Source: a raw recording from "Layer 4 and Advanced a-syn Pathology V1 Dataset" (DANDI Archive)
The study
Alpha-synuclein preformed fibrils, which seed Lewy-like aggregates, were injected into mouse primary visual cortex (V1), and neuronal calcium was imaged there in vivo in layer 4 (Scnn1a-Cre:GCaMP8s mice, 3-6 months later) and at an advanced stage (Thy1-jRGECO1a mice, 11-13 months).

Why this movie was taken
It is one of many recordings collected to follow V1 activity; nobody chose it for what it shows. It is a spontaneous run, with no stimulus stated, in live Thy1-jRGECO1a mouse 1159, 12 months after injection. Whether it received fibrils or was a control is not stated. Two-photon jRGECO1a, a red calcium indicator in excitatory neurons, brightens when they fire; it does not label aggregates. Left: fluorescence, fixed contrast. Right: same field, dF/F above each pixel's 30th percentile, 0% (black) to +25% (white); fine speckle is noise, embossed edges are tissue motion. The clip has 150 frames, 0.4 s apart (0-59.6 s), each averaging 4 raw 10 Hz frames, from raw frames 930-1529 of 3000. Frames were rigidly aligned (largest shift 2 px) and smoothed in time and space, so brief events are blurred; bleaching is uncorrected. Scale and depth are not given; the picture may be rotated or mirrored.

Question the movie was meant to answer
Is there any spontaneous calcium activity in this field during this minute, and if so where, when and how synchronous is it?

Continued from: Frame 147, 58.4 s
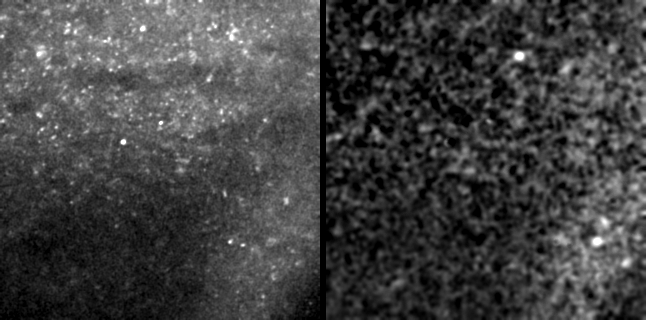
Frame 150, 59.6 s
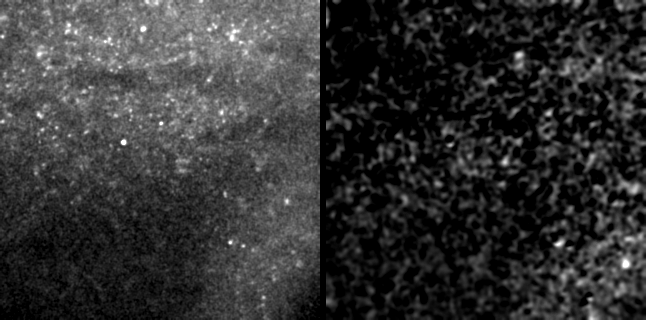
The last shared volley peaks and ends within about a second, leaving one cell firing strongly. The jRGECO1a rise, at 58.4 s strongest in the strip and the right-hand tissue, peaks across the field at 58.8 s, about 12% in the strip, 9% in the right-hand indicator-rich tissue and dim region, and only 4% on the left; it weakens by 59.2 s and is low by 59.6 s except in the strip, still 5% up. This lead and late decline fit right-biased input. The puncta blur and the tissue shifts as the signal peaks, so motion may add to the rise, but sharpness has not recovered by 59.6 s, so the fall is mainly calcium clearance.

The strip source that fired before the rise is gone by 58.8 s, so its burst stopped before the volley did. Its lower neighbour stays bright to 59.6 s, with a faint raw patch there, probably firing on. A source in the indicator-rich tissue saturates from 58.4 to 59.2 s, then dims; it had also fired with the second and fifth volleys. Left-sided sources appear only at 58.8 s. Recruitment is therefore staggered within the volley. The bright spot beside the paired puncta is a soft patch several times stronger than the tissue shift would produce, at the site active at 28.0 s, so it is probably a cell firing, with motion adding its dark flank.

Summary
JRGECO1a reports calcium entering excitatory neurons as they fire. Diffuse rises probably reflect many dendrites and axons sharing input; compact signals probably reflect single somata or dendritic segments. The indicator decays in a fraction of a second in such mice (PMC6181368), so longer signals mean continued firing.

From near rest at 0 s, the network produced repeated diffuse rises of roughly 4-10%: peaking around 2, 9.2-9.6, 14.8, 18.8, 26, 28.8, 30.4-31.6 and 33.2 s. It was then mostly quiet from 35 to 48 s, with weak regional activity at 36-40 and 46 s and isolated firing. Shared rises returned at 49.2-49.6, 51.2 (right-biased), 54 and 58.8 s (right-biased). The dim region took part in most of them nearly in proportion to its baseline; the dF/F map damps dim pixels and makes it look weaker. Individual sources led, joined, outlasted or ignored the rises, and many fired repeatedly. One soma-sized cell in the right-hand strip was active at 6, 9-10, 22, 26.4, 30-31.6, 48 and 56-58.4 s.

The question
The movie largely answers it: spontaneous activity is clearly present. The best evidence is local: the strip cell at 22.0-22.4 s and 30.0-31.2 s, the source at 28.4-28.8 s and the low strip source at 52-56.4 s, all visible in raw fluorescence and far above what tissue movement could produce. At 10.0 s separate sources remain bright as a volley ends, while 47.2 s is near silent. Synchrony is loose. Regional signals correlate with no overall lag (about 0.7 between left tissue and strip, 0.9 within the indicator-rich tissue), yet single volleys reached regions up to about 1 s apart, and sources were staggered by 0.4 s to over a second or fired alone. About a dozen shared rises occurred, but exact synchrony, count and neuropil amplitude stay uncertain because of smoothing. Puncta lost sharpness at 9.2-10 s, 50.8-51.2 s and after 57 s, so movement or defocus may distort those rises; most others came without it. One other recording of this animal and one of another mouse show diffuse fluctuations at a similar rate. One animal of unstated treatment cannot show an alpha-synuclein effect.

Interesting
1. Neighbouring regions can activate separately, in either order. The strip led by about 0.8 s at 1.2 s, the indicator-rich tissue led by as much at 7.6 s, the left side rose almost alone at 38 s, and the strip led at 50.8-51.2 s. They may receive partly independent inputs. Fairly sure of the timing, less of the cause; test by correlating regional signals over all 3000 frames, with motion regressors, or by imaging their input axons.

2. Shared rises came every 2-7 s until about 33 s, then largely paused. The tissue also shifted at 50.8 s as a rise began. Arousal or locomotion may gate the volleys. Low confidence, since several volleys came without any shift, and a step at 20-20.8 s brought only a weak rise; test with pupil and running records plus a calcium-insensitive reference fluorophore.

3. The compact bright puncta stayed at nearly constant brightness while the tissue around them rose and fell, and their edge signals followed tissue movement. This also argues against fluctuating illumination as the cause of the volleys. They may be lysosomal indicator, known for jRGECO1a (PMC4846379), or lipofuscin. Fairly sure they are mostly inert, unsure what they are; test with emission spectra, uninjected and indicator-free aged mice, and LAMP1 and phospho-synuclein staining.

